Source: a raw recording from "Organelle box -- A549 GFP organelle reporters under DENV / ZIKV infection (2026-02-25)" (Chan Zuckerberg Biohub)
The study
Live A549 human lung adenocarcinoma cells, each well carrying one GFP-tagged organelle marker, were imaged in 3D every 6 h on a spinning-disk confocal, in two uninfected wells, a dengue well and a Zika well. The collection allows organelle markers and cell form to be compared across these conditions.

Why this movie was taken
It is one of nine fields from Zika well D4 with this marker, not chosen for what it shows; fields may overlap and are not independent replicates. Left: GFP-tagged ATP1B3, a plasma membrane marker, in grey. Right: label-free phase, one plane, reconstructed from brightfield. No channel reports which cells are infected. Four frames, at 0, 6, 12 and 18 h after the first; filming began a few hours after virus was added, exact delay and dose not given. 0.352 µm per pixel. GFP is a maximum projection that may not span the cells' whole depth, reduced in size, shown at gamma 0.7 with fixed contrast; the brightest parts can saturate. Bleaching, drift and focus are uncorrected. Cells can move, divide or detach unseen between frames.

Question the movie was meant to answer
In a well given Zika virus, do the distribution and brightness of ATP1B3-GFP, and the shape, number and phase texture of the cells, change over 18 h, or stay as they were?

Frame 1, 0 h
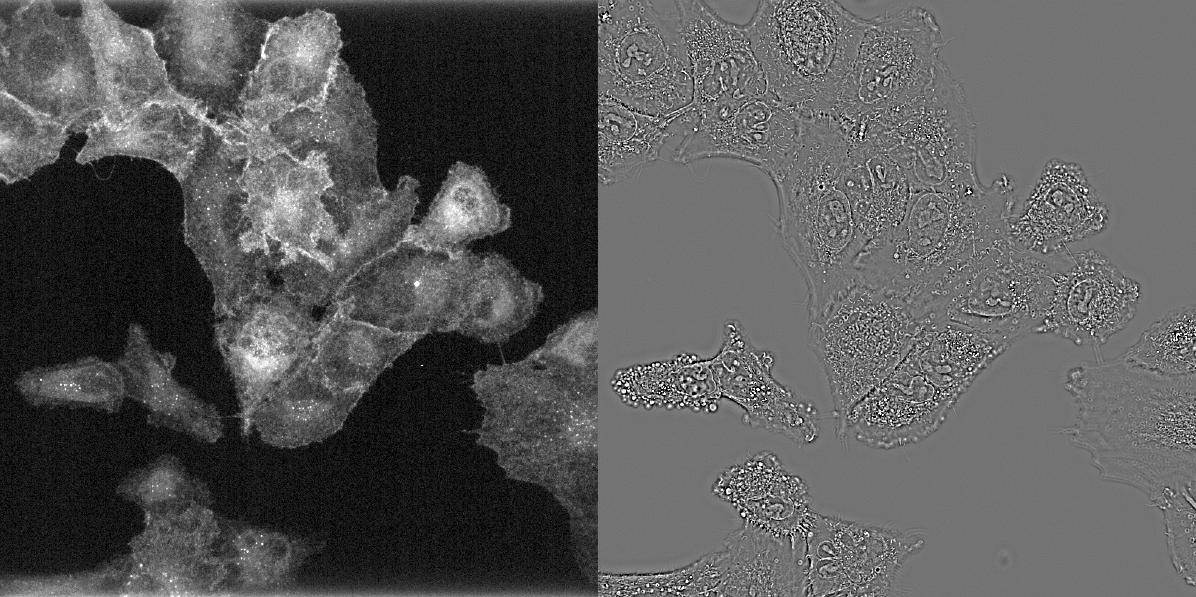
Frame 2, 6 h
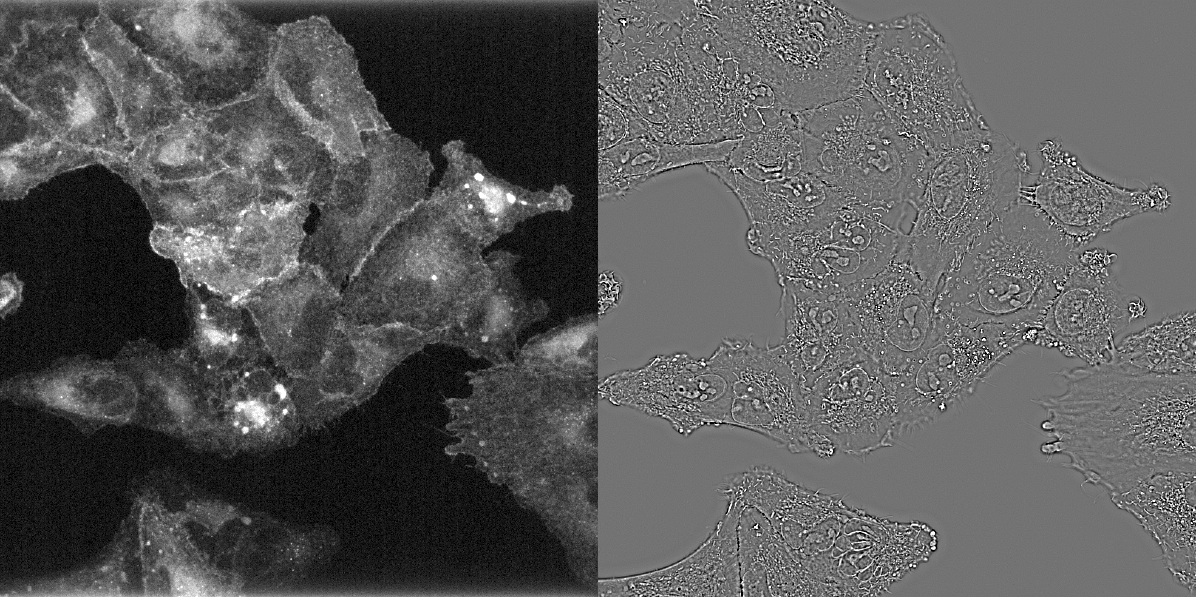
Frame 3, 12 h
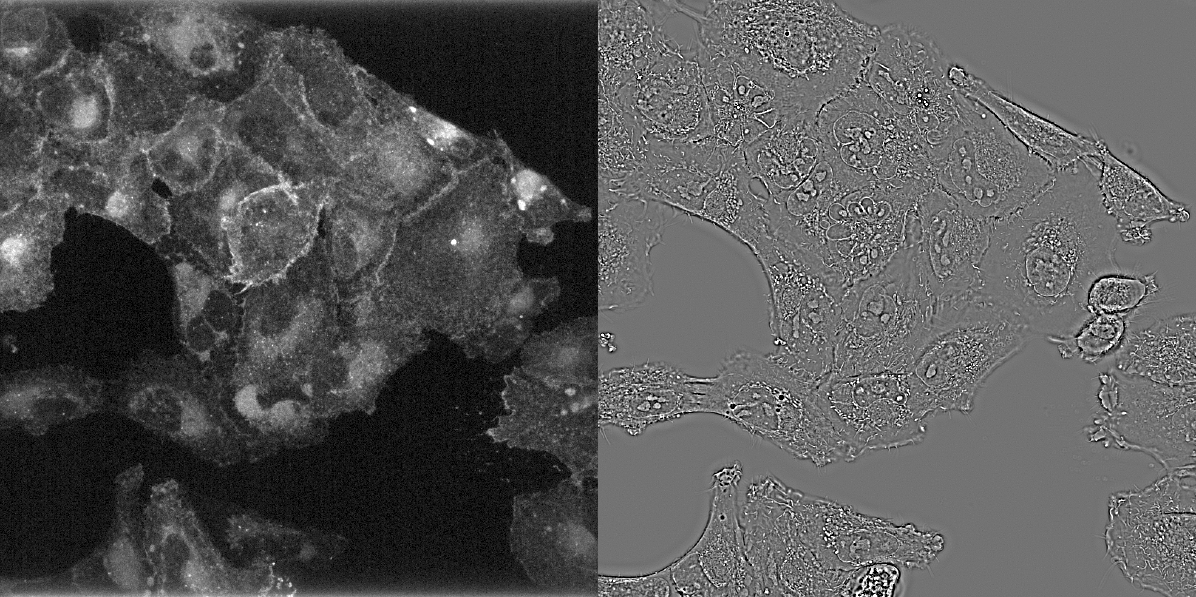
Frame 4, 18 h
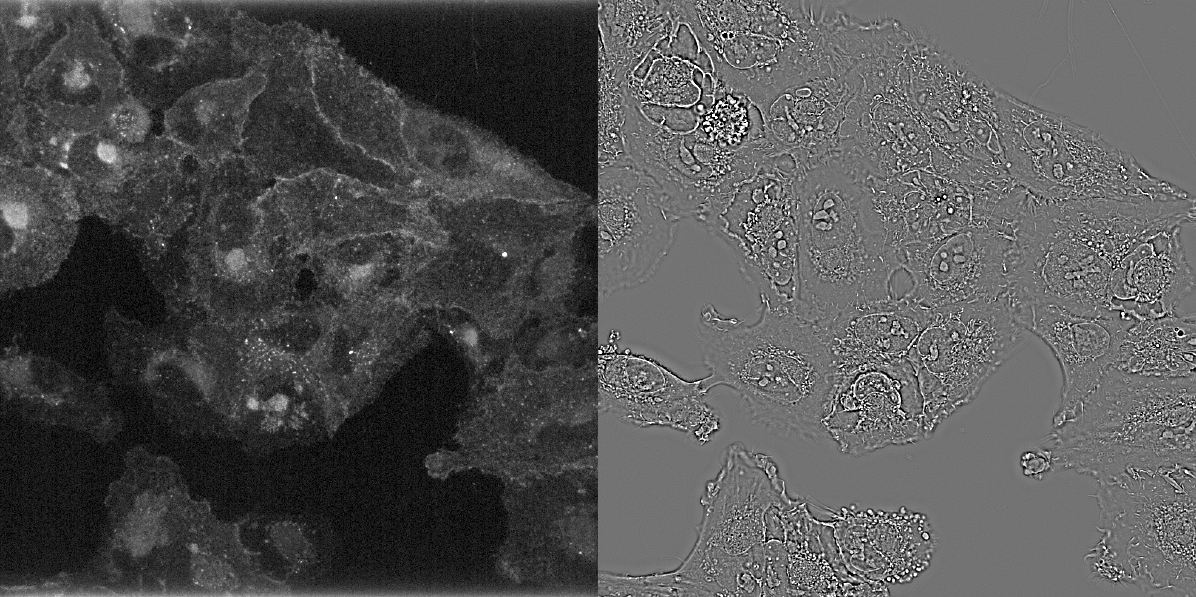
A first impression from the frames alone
ATP1B3 collects in smooth, compact juxtanuclear bodies while cell borders dim. Seen: central pools that are diffuse at 0-6 h become sharply bounded, smooth, rounded masses at 12-18 h, one per cell, and stay conspicuous while borders and cytoplasm fade. At 18 h several look smaller and rounder than the 12 h examples. Known: the β subunit must leave the ER with α to reach the surface, and Zika gathers ER beside the nucleus. Inference: newly made subunit may be held in a rearranged ER or Golgi compartment, so surface supply falls. An unassembled β subunit or an aggresome-like body would look similar. Only one Zika well was filmed.

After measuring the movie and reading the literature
Surface sodium-pump marker gathers beside nucleus during Zika
In three fields of the one well given Zika virus, 13 of 23 bright spots sampled at 18 h were sharp, rounded bodies holding a GFP-tagged sodium-pump subunit that should sit on the cell surface, against 0 of 16 in uninfected wells, which resembles the virus's known balling-up of the cell's endoplasmic reticulum, though no stain here shows what the bodies are.

What could not be tested comes first. Nothing here marks ER, Golgi, viral protein or infected cells, there is one Zika well, and the images are projections without the stack. The identity and cause of the bodies are therefore inferred.

The sodium pump's beta subunit is made in the endoplasmic reticulum (ER), pairs there with alpha, and travels to the surface (abstracts). In uninfected A549 cells it outlines borders and gives a soft glow by the nucleus. In the Zika well the glow becomes sharp-edged, rounded bodies. When the most prominent pools were cropped, contrast-normalised, shuffled and scored, 13 of 23 at 18 h in three Zika fields were compact, against 0 of 12 at 0 h, 0 of 16 uninfected and 0 of 8 dengue; with borderline crops 16, 0, 1 and 3. I had seen the fields before, so blinding was partial. An automatic detector agrees: 10, 13 and 8 in Zika fields at 18 h, 5 in dengue, 3 and 0 in uninfected, although one uninfected field gave 5 at 6 h and contrast alone did not separate the wells.

Mean cell signal drops 53% in the main movie and 30% in ZIKV_8, against 3-6% in uninfected wells, so common bleaching is not the cause. But dengue also loses 29%, pools dim too in the main movie, the whole-field pool-to-border ratio there falls (11.9 to 9.8), and ZIKV_8 borders dim no more than uninfected ones. A local core-to-border ratio rises in all three Zika fields (for example 1.43 to 1.71 in the main movie), in different cells. Concentration by the nucleus is thus seen; transfer from the surface, or starved surface supply, is not shown. Reduced synthesis or faster turnover would fit.

'One per cell' needs amending: at 6 h several Zika cells hold many 1-3 um bodies, and droplet density rises in Zika and dengue fields but not in uninfected ones. Many small clusters, then large central bodies, is the published course of Zika compartments: ER clusters merge and converge beside the nucleus into 50-300 um2 bodies (PMC10754076). Median bodies here are 44-96 um2 at 12-18 h. The best reading, about 70%, is ER-resident ATP1B3 swept into that compartment; a compacted Golgi or centrosomal pool is the main rival.

Projection could exaggerate a thick perinuclear zone, but uninfected cells under the same projection show no clear bodies (0 of 16).

No paper accompanies the record, and searches found no ATP1B3 in Zika compartments. ER retention of the pump's beta subunit in alveolar cells under high CO2 (PMC7073107) is the nearest cargo result. What is new is the cargo in a known rearrangement, from one well.

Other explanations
Golgi or centrosome-associated pool made compact by infection: 15-20%; for, single site by the nucleus, and Zika compartments form round the centrosome with Golgi on them; against, many peripheral 1-3 um bodies at 6 h, and Golgi reported more dispersed in Zika cells. Aggresome, stacked-ER (OSER-type) membrane or unassembled beta subunit without a viral compartment: 5%; would have to arise only in the virus well. Lysosomal or autophagic accumulation: about 5%; fits small puncta, less the large bodies. Well difference unrelated to virus (seeding, dish position): about 5%; only one Zika well, though 0 h crops look ordinary (0 of 12). Projection or cell rounding: a maximum projection could brighten a thick perinuclear zone, and no z-stack was available to test it; but uninfected cells under the same projection give diffuse glow, not sharp edges (0 of 16), so it is unlikely as the whole cause. Bleaching: rejected by uninfected wells on the same schedule. Saturation: at most 0.3% of pixels. Focus: fine contrast does not fall in Zika fields, but this measure is confounded by noise as signal drops; sharp borders remain visible.

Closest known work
Nearest: PMC10754076 (opened): live imaging of an ER marker in Zika-infected HeLa cells; ER clusters at many sites grow, merge and converge into perinuclear compartments of 50-300 um2 with NS proteins and dsRNA; dengue also. Same form, size and order; differs in marker (ER reporter, not a surface-pump subunit) and cell line. What is left as new: a surface-pump subunit seen in such bodies in A549. PMC7708840 (opened in part): dense crescent-shaped central ER in Zika-infected U87, fixed at 48 h. PMC13517270 (opened in part): Zika compartment beside nucleus, toroidal or spherical, recruits ER and Golgi; NS3 suffices. PMC7073107 (opened in part): high CO2 retains Na,K-ATPase beta subunit in the ER of alveolar cells and lowers surface pump, A549 used; same kind of cargo and proposed mechanism, no virus, no compact body. PMC10698153 (opened): proteome of Zika-remodelled ER; no match for ATP1 in the text, supplementary tables not seen. PMC7363852 (opened in part): pump inhibitors block Zika; no ATP1B match, no pump localisation in the passages returned.

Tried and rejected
Contrast-only detection separated wells poorly, because uninfected cells have bright diffuse pools; replaced by edge sharpness and then by a shuffled gallery. Whole-field pool/border ratio did not rise in the main movie; the local ratio from sampled pools did, but not in tracked cells. No per-cell tracking was done at 6 h spacing. No z-stack to test the projection. Bleaching and saturation rejected. A folder (other9) was in the sandbox without my opening it and was not used. Searches for flavivirus-driven relocation of the sodium pump or other surface proteins found nothing direct.

